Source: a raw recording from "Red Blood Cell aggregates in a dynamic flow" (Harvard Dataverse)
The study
Human red blood cells in their own plasma are sheared by a co-flowing stream in a microchannel, and an automatic method detects aggregates and labels them by size. The collection covers two samples, three hematocrits and five flow rates, one recording each; sample and temperature are confounded.

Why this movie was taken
It is the sample #6 recording at 10% hematocrit, 23 °C, 7.5 µL/hr (listed shear rate 4.7/s). Transmitted light, 20X, cropped to the blood layer; entraining fluid above, wall below and right-to-left flow are inferred. Only the processed video exists. The tint is not a stain or an identity: it codes detected size in each frame, blue small, green medium, red large (order inferred, limits unknown). Black circles appear to mark centroids. Touching or overlapping cells can be tinted as one object, so a colour change need not mean binding or break-up. Motionless specks are probably dirt. 60 frames, 0.125 s apart, 0 to 7.4 s, subsampled from 160 frames/s; about 0.54 µm/pixel (inferred). Time since flow onset is unknown; no stimulus is recorded.

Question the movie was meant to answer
What sizes of red cell aggregate are detected in the sheared layer under these conditions, and how are they arranged over time?

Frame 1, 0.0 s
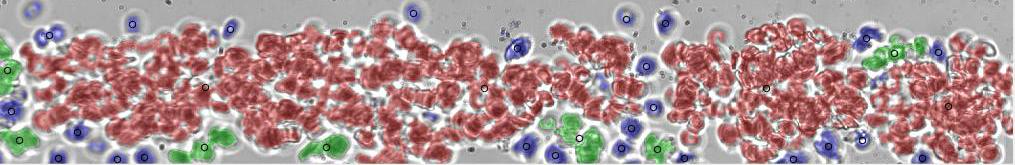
These are human red cells in their own plasma: flexible, nucleus-free discs whose membranes can press face to face. In plasma generally, fibrinogen and other large proteins favour reversible aggregation, by bridging cells or by depletion attraction, against the repulsion of the negatively charged cell coats; shear pulls the contacts apart. The recording asks what sizes of aggregate the detector finds at a low listed shear rate, 4.7/s, where attraction can plausibly hold cells together.

The layer is already strongly clustered. A few large-class networks, each spanning many cells, fill most of its depth, separated along the flow by looser stretches with plasma gaps. Small-class objects, mostly lone cells or tight groups, lie along the border with the entraining fluid and near the wall, where medium-class clusters also sit. Cells within the networks form irregular, branching clumps rather than long, orderly rouleaux, and in the close-up some join the mass only through narrow or overlapping contacts.

The large networks therefore probably mix adherent aggregates with cells merely crowded or stacked in depth, so their detected size may exceed their bonded size. One frame cannot tell these apart; neighbours that keep their arrangement while travelling would favour real adhesion.

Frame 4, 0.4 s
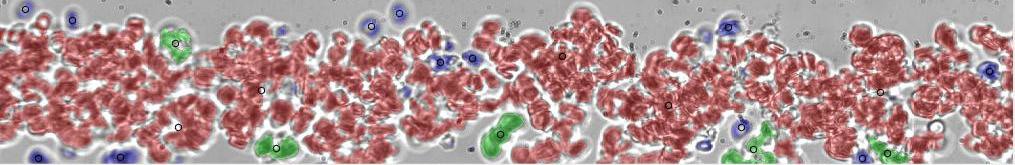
The layer is being sheared: red cells farther from the wall overtake those beside it. A pale, scalloped cell at the free border travels downstream at roughly 370 µm/s, while a two-lobed cluster near the wall covers only about 70 µm/s. The scalloped cell outpaces the layer itself, however. Cells that can be followed typically go from about 70 µm/s beside the wall to about 180 some 30 µm above it, then only to about 180-200 out to the border. The gradient is therefore near the listed 4.7/s only close to the wall, where contacts are tested hardest, and much weaker in the outer layer.

That two-lobed cluster keeps its general form as the detector assigns it to the medium class, then to a large network, then to medium again. The change probably reflects contact or overlap with passing cells more than growth and break-up. Blurred lone cells along the border drift at only about 20 µm/s, probably because they lie close to the channel's floor or roof. Cells therefore overlap in view while moving at different speeds, strengthening the suspicion that network size overstates bonded size. Parts of the upper clumps stay recognisable as they travel, consistent with local adhesion within them.

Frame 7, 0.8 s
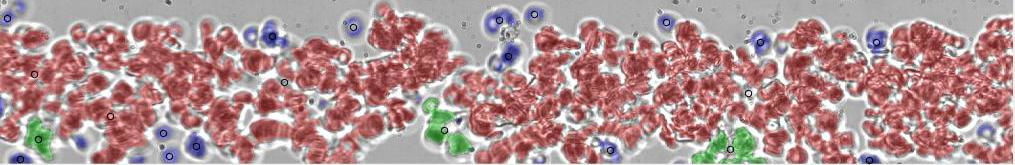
The shear carries a compact, many-celled clump along the free border at roughly 270-280 µm/s, and its domed outline and steep trailing side stay recognisable throughout. The gradient is shallow this far from the wall: cells that can be followed go from about 155 µm/s at mid-layer to about 200 at the border, so the strain over this interval is probably less than one. The persistence is consistent with adhesion inside the clump, but a loose crowd carried at nearly one speed could also keep its outline. The next clump, seated slightly deeper, follows more slowly, so the plasma notch between them widens, with lone cells within it. This may be differential transport rather than rupture.

The blurred border cells confirm that detected size can exceed bonded size. One drifting at about 20 µm/s goes from small class to large and back to small as faster cells pass; another is absorbed into the large class when the domed clump reaches it. Such a speed mismatch fits overlap at different depths. Border clusters also turn briefly medium-class, then large again, without obvious dispersal.

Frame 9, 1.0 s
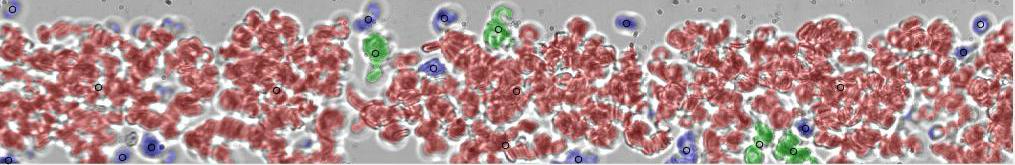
The shear is lining up two gaps that began in different parts of the layer. The domed clump still travels at about 280 µm/s with its peak recognisable, and the notch behind it slides over the near-wall plasma gap, which moves only a few tens of µm/s. By 1.0 s the two form a nearly full-depth plasma break. The clump's tail, which touched or overlapped the following mass at 0.8 s, has separated, yet both sides remain many-celled. This favours differential transport and loss of a weak or apparent contact over cohesive rupture, so spacing between large networks can change without much break-up inside them.

A slow, blurred border object appears behind the clump as it leaves, while another ahead disappears into its front, as expected if cells overlap at different depths. The medium-class object in the break has two parts joined by a narrow contact; I cannot trace it reliably enough to call it newly bonded.

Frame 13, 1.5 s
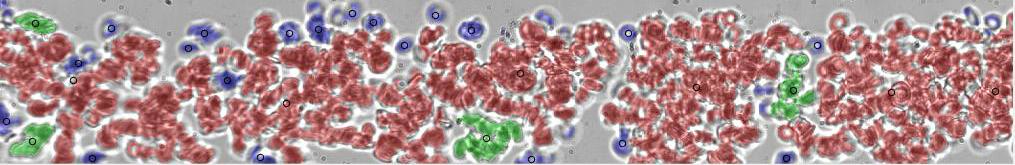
Shear now undoes the full-depth break it had just made. The domed clump runs ahead at about 260 µm/s, recognisable to roughly 1.3 s before it begins to leave, while cells of the following mass slide over the slower near-wall plasma gap. By 1.3 s the detector again finds a large network over that gap. The earlier break was therefore a brief alignment of gaps, not lasting fragmentation, and the reconnection need not mean new bonds.

Farther upstream, a slanted seam between two dense masses, its border end trailing, becomes nearly upright by 1.5 s, as expected when the outer cells move faster. Both masses remain many-celled.

Near the wall, a two-lobed cluster keeps its shape from 1.3 to 1.5 s at about 60 µm/s, consistent with local adhesion where cells pass overhead. The extra small-class cells along the border behind the departing clump are probably partly cells no longer overlapped by it; shedding is possible but not seen.

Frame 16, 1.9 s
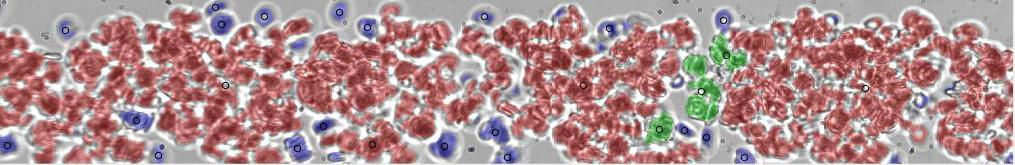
Shear tips the plasma seam between the two dense masses past upright, so its border end now leads. The outer front of the following mass has advanced at roughly 200 µm/s and its deeper front at about half that, leaving outer cells overhanging a near-wall plasma pocket, where a lone cell creeps at about 35 µm/s. A raised peak on this mass stays recognisable at about 220 µm/s, so local cohesion remains plausible while the mass as a whole tilts.

In the loose gap upstream, medium-class clusters are absorbed into large objects at 1.8 s, then medium-class objects appear again by 1.9 s. I cannot match the individual cells, so this need not mean binding and release. The dense region replacing looser cells and plasma in the downstream mass mostly arrives from upstream, which argues for transport rather than local compaction. A blurred border cell still drifts at only about 17 µm/s, supporting slow motion near the floor or roof.

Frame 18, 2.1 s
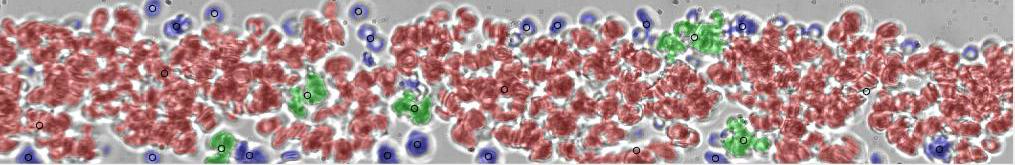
Shear is drawing out the seam between two dense masses. At 2.0 s, cells that had been counted in the large networks stand apart in a near full-depth column of small- and medium-class objects. By 2.1 s this column leans with its border end leading. Its outermost cell moves at about 210 µm/s, a mid-depth cluster at roughly 120, and a lone near-wall cell at about 55, a gradient near 3/s, somewhat below the listed rate. The mid-depth cluster stays medium-class while its lobes appear to rearrange, which would suit a deformable aggregate held by a few contacts, but two frames cannot prove bonding. The seam may have lost weak contacts or only apparent ones.

Upstream, two networks separate at 1.9 s are detected as one at 2.0 s and separated again by 2.1 s, with a medium-class cluster near the border between them. Both remain dense, so one narrow contact or overlap probably changes the assigned size without comparable binding or break-up.

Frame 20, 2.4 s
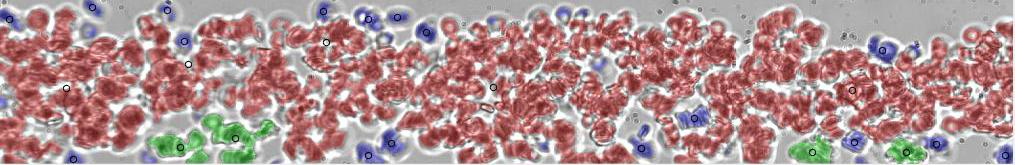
The layer keeps its large networks, but shear again changes which cells are counted with them. By 2.3 s the leaning column of small and medium objects has become part of a loose large-class stretch; the lone near-wall cells beneath it still creep at about 40-60 µm/s while denser cells pass over them. The column's medium cluster can no longer be followed, so I cannot say whether it bound or only touched. Near the wall the reverse happens: by 2.4 s two medium clusters stand out beneath a plasma pocket where large-class cells lay, probably because faster cells above moved on.

Some neighbours do look adherent. At 2.3 s a mid-depth row of about six parallel bands, roughly 2 µm apart and one cell diameter tall, looks like a short rouleau, discs stacked face to face as plasma-driven aggregation favours. I cannot trace it to 2.4 s, when a similar banded stack, elsewhere, is counted as small-class. The small class can therefore include genuine multi-cell aggregates.

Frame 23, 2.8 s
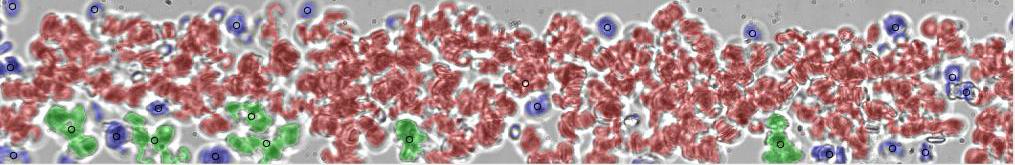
At near-constant crowding, the large networks now connect into one: centroid markers in large-class areas fall from about five at 2.4 s to three, then one near mid-view by 2.8 s. The detector has probably joined most of the layer through narrow contacts or overlaps, so its largest size now reflects crowding and field of view as much as adhesion.

Near the wall, shear does the opposite. A lobed cluster counted with the network at 2.6 s stands free as medium-class by 2.8 s, trailed by a tilted lone cell. Both move at roughly 80 µm/s while faster cells pass above. Their matched speed fits shared near-wall flow, and the separation may be lost overlap or a weak bond breaking.

At the free border, a peaked clump keeps its form at about 160 µm/s, though it turns medium-class at 2.5 s and then large again. That again favours local cohesion despite changing labels. The following mass gains on it, narrowing the notch between them.

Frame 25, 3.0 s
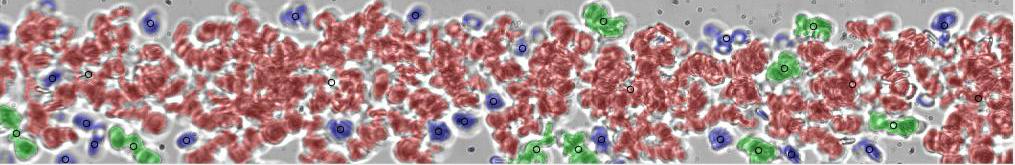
The layer-spanning network was a short-lived connection rather than a lasting aggregate: at similar crowding, centroid markers in large-class areas rise from one at 2.8 s to three, then about five by 3.0 s. Dense masses persist beside each new division, as expected if only narrow contacts or overlaps were lost. One division runs obliquely across the layer, where separated small-class cells link a plasma gap near the wall to looser cells above.

At the free border, the peaked clump stays recognisable at about 145 µm/s but turns medium-class by 3.0 s, as does another raised cluster behind it. Each probably lost a thin link to its mass; detachment of a bonded aggregate is possible.

Near the wall, a slender, probably edge-on cell travels at about 185 µm/s and passes a blurred small-class cell moving at only 50, although both lie at similar distances from the wall. This strongly suggests they occupy different heights between the channel's floor and roof, so overlap can inflate detected size here too.

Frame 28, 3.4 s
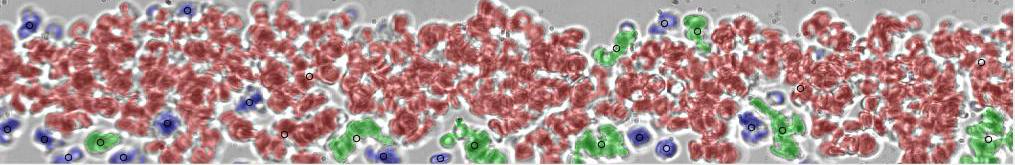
Shear keeps remaking contacts between the large masses while much of their interior stays crowded. The oblique division seen at 3.0 s is bridged at 3.1 s, open at 3.3 s and bridged again by 3.4 s, as it travels and becomes more upright. Contact this brief suggests cells touching or overlapping in passing, more than durable bonding.

The peaked border clump rejoins the large class at 3.1 s and keeps its peak at about 165 µm/s. This weakens the earlier possibility that it had detached and again suggests local cohesion. Behind it, a division fills with small-class cells at 3.3 s; by 3.4 s some probably belong to an elongated medium-class object, though binding is unproven.

Near the wall, a rounded cell linked by a narrow neck to a medium cluster appears to separate by 3.4 s, a possible weak bond breaking. Downstream, a plasma cleft running along the flow leaves a near-wall band counted as its own large object, probably because faster cells above slid off it.

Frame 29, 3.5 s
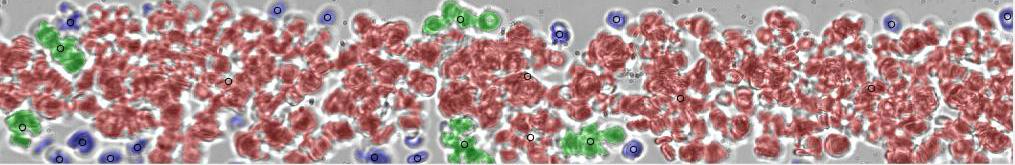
Shear shifts contacts among near-wall red cells while the larger masses stay crowded. The near-wall band that was its own large object at 3.4 s no longer has a separate centroid. Large-class cells still lie on both sides of an open, oblique plasma cleft here, so the band probably rejoined the network through contact or overlap elsewhere, without the cells closing ranks.

Beside the wall, a medium cluster and the lone cell trailing it both advance at roughly 100 µm/s, and the cell now appears as the cluster's trailing lobe. Their matched speeds put them at similar heights in the flow, so this could be real capture, though a touch would look the same. Farther downstream, a probable two-lobed medium cluster becomes small-class, so labels change both ways.

At the free border, part of what is probably the peaked clump turns medium-class again, as it did at 2.5 and 3.0 s. Such repeated relabelling fits a thin link to its mass. I cannot follow the elongated medium object behind it.

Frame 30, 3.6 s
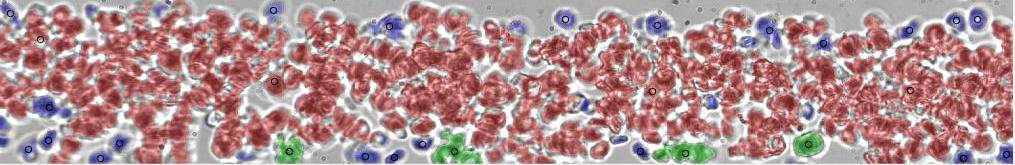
Shear carries the crowded red cells onward, with little sign that the larger masses are dispersing. At mid-depth, a clump bordering the oblique plasma cleft probably advances at about 120 µm/s; cells above it keep pace, so the cleft moves downstream and dense cells replace it. The two groups keep their relative places, consistent with local adhesion, though shared flow would do the same over 0.125 s. Two banded groups within this mass resemble short, face-to-face stacks; whether they have just formed is unclear.

Near the wall, three medium-class objects now stand out where mostly large-class cells lay, while the cluster suspected of capturing a lone cell is no longer separately labelled, leaving capture unresolved. A lobed border cluster has also probably rejoined the large class.

One blurred border cell creeps at about 17 µm/s, while another lone border cell probably travels near 210, again implying different heights and possible overlap.

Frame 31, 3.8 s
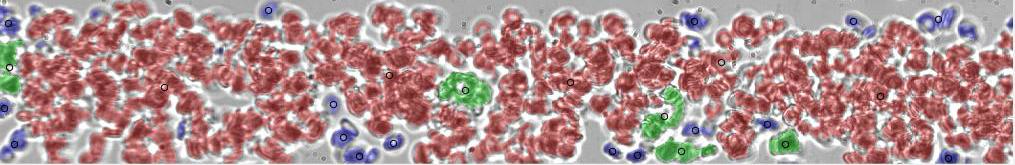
Shear carries the crowded layer onward and again trims objects from its large networks without obvious dispersal. At mid-depth, a compact cluster enclosing a small plasma space stands out as medium-class where this stretch was counted with the large network, and dense masses remain on both sides. Farther upstream, a curved medium-class strand also separates toward the wall. Large-class centroids rise only from about four to five, so losing a few links or overlaps could explain both objects; bond rupture is possible but unproven.

Near the wall, of the three medium clusters seen at 3.6 s only the most downstream one probably rejoins a large object. The middle one probably keeps its body at roughly 80-90 µm/s, while its small leading lobe now stands apart as a small-class object and another lobe touches its trailing end. The most upstream one stays compact and medium-class at about 100 µm/s. Their persistence is consistent with local adhesion, and the lost lobe may be a weak bond or only a lost touch. A blurred border cell creeps at roughly 20 µm/s, again suggesting a different height.

The medium-class object at the downstream exit is cut by the field edge, so its assigned size may understate the cluster it belongs to.

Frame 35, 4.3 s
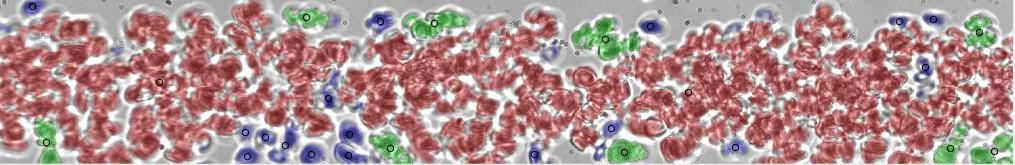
Shear again makes and closes a deep break in the layer. At 4.0 s a border notch lies over a near-wall plasma pocket, with only small-class cells and one medium cluster between dense masses; by 4.1 s the masses touch or overlap, and by 4.3 s the pocket is largely covered. Large-class centroids fall from five to two without obvious compaction, so this mostly reflects links, not massive aggregation.

Farther downstream, cells counted as large near the wall now stand out as a small-class group. One creeps at about 35 µm/s while another, equally far from the wall, gains on it at about 80. Different heights and lost overlap explain this as well as shedding does.

At the free border, a rounded cell with a tail of neighbours travels at about 125 µm/s, medium-class at 4.0 and 4.1 s, then probably part of the large network at 4.3 s. Binding is possible, but contact would look the same. I cannot follow the earlier mid-depth cluster enclosing plasma.

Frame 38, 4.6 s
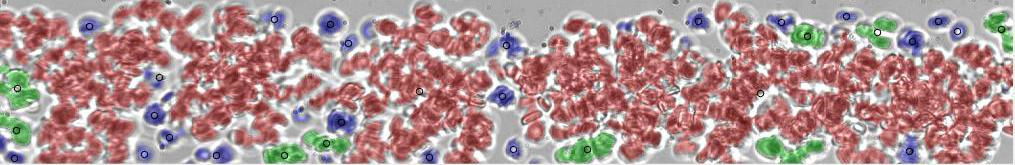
Shear reopens a deep break over the same near-wall plasma pocket that passing cells had largely covered at 4.3 s. The pocket itself creeps on at roughly 80 µm/s, well behind the outer layer, so it is exposed again when a looser stretch of outer cells passes over it. It holds a sparse column of small and medium objects by 4.4 s, and by 4.6 s only small-class cells lie in the plasma between two dense masses. A lobed border cluster, recognisable to 4.5 s at about 215 µm/s, outruns a near-wall cell in the gap moving at about 125, and by 4.6 s has probably been counted with the downstream mass. Outer cells moving off the pocket therefore explain much of the clearing, although weak contacts may also have broken. Farther downstream, a medium-class column seen at 4.4 s is back in a large object by 4.5 s, suggesting brief loss of contact or overlap.

At the free border, a peaked clump turns medium-class at 4.4 and 4.5 s, then probably large again, moving at about 140 µm/s. A looser fringe of small and medium objects enters behind it. This probably reflects incoming cells more than shedding, since the dense layer beneath shows no clear dispersal.

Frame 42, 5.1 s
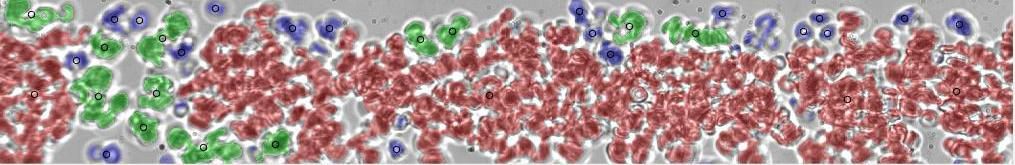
Shear closes one break while another opens downstream. The break that looked persistent at 4.6 s was not: its outer part is bridged by 4.8 s, its near-wall remnant slants by 4.9 s as outer cells overrun it, and by 5.0 s it is mostly covered. By 5.1 s the detector spans this join with one large object.

Downstream, the loose stretch turns into a deep plasma break, crossed by 5.1 s mainly by separate medium-class clusters. Some probably belonged to the large network at 5.0 s. Clear plasma now surrounds several many-celled pieces, so this is one of the better candidates for a network parting into smaller aggregates, although lost overlap remains possible and I cannot trace each piece.

Near the wall there, a lone cell at about 100 µm/s catches another at roughly 30, and by 5.1 s they probably form one two-lobed small-class object. This is an encounter; whether they bind or pass at different heights is unresolved.

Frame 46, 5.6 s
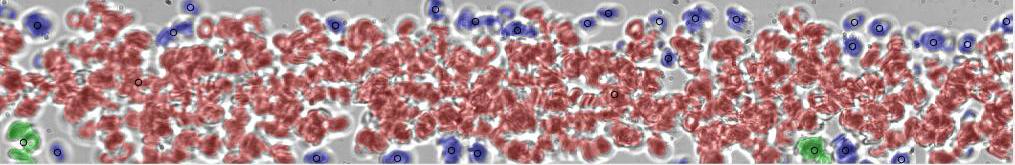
Shear closes the downstream break, and the layer again becomes almost one connected object: large-class centroids fall from four at 5.1 s to two at 5.6 s, while small plasma spaces persist inside. By 5.3 s, cells at mid-depth in the break are already counted as large through a thin chain, while clusters at the free border stay medium-class and move at roughly 160 µm/s. This weakens the earlier reading of the break as a network parting; narrow links were probably lost and regained.

Near the wall, an elongated medium cluster upstream becomes two objects by 5.5 s. They stay adjacent, advancing at about 50-90 µm/s, and one is small-class by 5.6 s. A weak bond may have failed, but lost overlap fits too. The two lone cells that met at 5.1 s probably separate by 5.3 s, favouring passage over binding.

At the border, only small-class objects remain labelled apart from the network at 5.6 s; one medium cluster probably divides into smaller groups, while I cannot trace the others.

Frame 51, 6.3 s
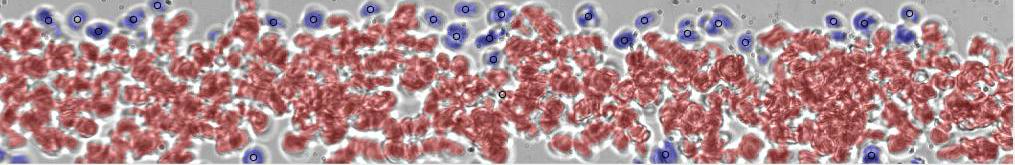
Shear carries a slightly more crowded layer onward, and contacts between its large masses keep flickering. Cell cover at mid-layer rises from about 73% to 77%, while large-class centroids go from two at 5.6 s to one, four, one, two and one by 6.3 s. Such fast reversals suit narrow links or overlaps being lost and regained, so the single network now labelled is again probably not one bonded aggregate. The dense patch in the upstream part mainly came in with the flow, so the added crowding need not mean local compaction.

At the free border, a raised column of cells travels steadily at about 165 µm/s from 5.8 to 6.3 s. It turns medium-class at 5.9 s, then large again, which again favours local cohesion despite relabelling. A mid-depth row of about five parallel bands at 5.9 s looks like a short rouleau; a similar row lies downstream at 6.0 s, but I cannot prove it is the same.

By 6.3 s no medium-class object remains. About two dozen small-class objects line the border, while those free beside the wall have fallen from about seven to four. Cell cover beside the wall scarcely changes, so contact or overlap with the denser layer explains this as well as capture.

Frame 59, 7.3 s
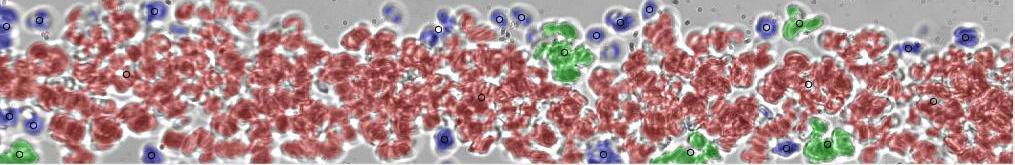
Shear carries the crowded layer onward while links between its large masses keep flickering: large-class centroids go from one at 6.3 s to four at 6.8, two at 6.9 and four at 7.3 s, yet the layer stays dense. Narrow contacts or overlaps still explain this better than repeated bond rupture and re-formation.

At the free border, two neighbouring cells or tight groups travel together at about 130-140 µm/s from 6.6 to 7.3 s. One is counted with an adjoining cell as a medium object at 6.8 s, and the two are small-class again by 6.9 s, so the relabelling probably reflects a brief touch. Small-class objects lying close together at 7.1 s probably make up most of a lobed medium object by 7.3 s; whether they have bound is unresolved.

Near the wall, a lone cell keeps to about 55 µm/s throughout. It stands free to 6.9 s, is counted with the large class at 7.0 and 7.1 s as denser cells touch or overlap it, and stands free again by 7.3 s, a clear case of relabelling without lasting binding. More objects stand free there by 7.3 s, which weakens lasting capture as the reason for the earlier scarcity.

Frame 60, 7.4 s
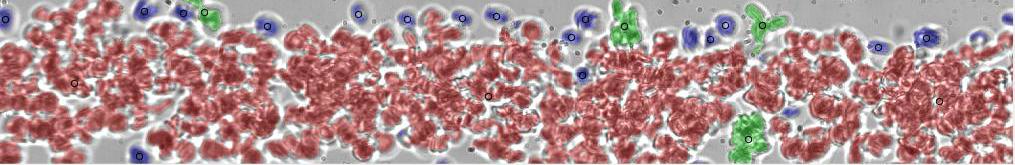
Shear ends the recording with a dense red cell layer whose large masses keep changing links. Large-class centroids fall from four to three, and both medium clusters beside the wall at 7.3 s have probably been counted with large objects, while a different near-wall cluster stands out as medium where large-class cells lay. Without clear compaction or dispersal, contact or overlap explains this better than net aggregation.

At the free border, a lobed medium cluster probably keeps its class at about 155 µm/s, consistent with local adhesion. A raised group once counted mainly with the network probably becomes medium-class; release is possible but not shown. Near the wall, a lone cell moves at only about 50 µm/s.

Over 7.4 s, small objects mostly occupy the layer's edges and large networks its interior. The balance between the edges shifts, though: free small objects beside the wall fall from about ten per frame for most of the recording to about four in the last second, while those at the border rise from about nine to sixteen. Some local groups probably adhere, but the largest detected sizes cannot be read as bonded aggregate sizes.

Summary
Human red cells in their own plasma can adhere reversibly, while shear brings neighbours together and pulls contacts apart. Here the layer was clustered from the start. Cells that could be followed went from about 70 µm/s beside the wall to about 165 some 30 µm above it, then changed little out to the free border, so shear was concentrated near the wall. Slow near-wall plasma pockets were repeatedly covered and exposed as the outer layer slid over them. A full-depth break at 1.0 s was overrun by 1.3 s, and the seam behind it tipped past upright by 1.9 s. One pocket underlay a break at 4.0 s, was largely covered by 4.3 s and open again by 4.6 s; that break was mostly covered by 5.0 s, and its downstream successor by 5.6 s. The networks briefly became one detected object at 2.8 s, divided by 3.0 s, and flickered between one and four objects from 5.6 to 7.3 s, while mid-layer cell cover rose only from about 73% to 77%. Links lost and regained by contact or overlap probably explain most of this. Some clumps kept their form while travelling, so local adhesion is plausible. I saw no clear net aggregation or break-up.

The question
The movie answers this partly. Large objects hold about 89% of the tinted area on average (81-94% by frame), medium about 5% and small about 6%, though medium objects briefly vanish at 6.3 s. Large objects, each spanning many cells, make up nearly all of the interior; small objects, mostly lone cells or tight groups, lie mainly at the free border, near the wall and in plasma gaps, and medium clusters share these places. This arrangement persists while individual labels change, but free small objects beside the wall fall from about ten per frame to about four in the last second, as those at the border rise from about nine to sixteen. True aggregate sizes remain unanswered: class limits are unknown, the field edge cuts objects, and passing cells inflate sizes, as at 0.8 s and for a lone near-wall cell at 7.0-7.1 s. In a related two-fluid study, overlap of aggregates in different planes likewise affected detected size [PMC6053157]. One recording cannot show an effect of shear, hematocrit or temperature.

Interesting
1. Domed or peaked border clumps stayed recognisable (0.4-1.3 s; 2.5-3.4 s) despite relabelling. They may be cohesive aggregates within a weakly linked layer. Low to moderate confidence: the velocity gradient is shallow there, so shared flow could also preserve form. Test by tracking cells at 160 frames/s and repeating in non-aggregating buffer, then with added fibrinogen.

2. Short banded rows (2.3, 3.6, 5.9 s) resemble rouleaux among irregular clumps. Crowding or shear may keep stacks short, or many may be hidden by orientation. Low to moderate confidence, because edge-on or overlapping cells can look banded. Test with confocal imaging of labelled membranes across hematocrits and shear rates.

3. Border cells slowed, from a typical 200 µm/s in the first second to about 150 in the last, while those beside the wall held at 70-80 and mid-layer cells at about 170-180. A general fall in flow is therefore unlikely; more border cells may have travelled away from mid-height, or the entraining stream may have dragged them less. Moderate confidence in the slowing, low in its cause. Test with tracer beads imaged at several heights alongside a pump-flow record.

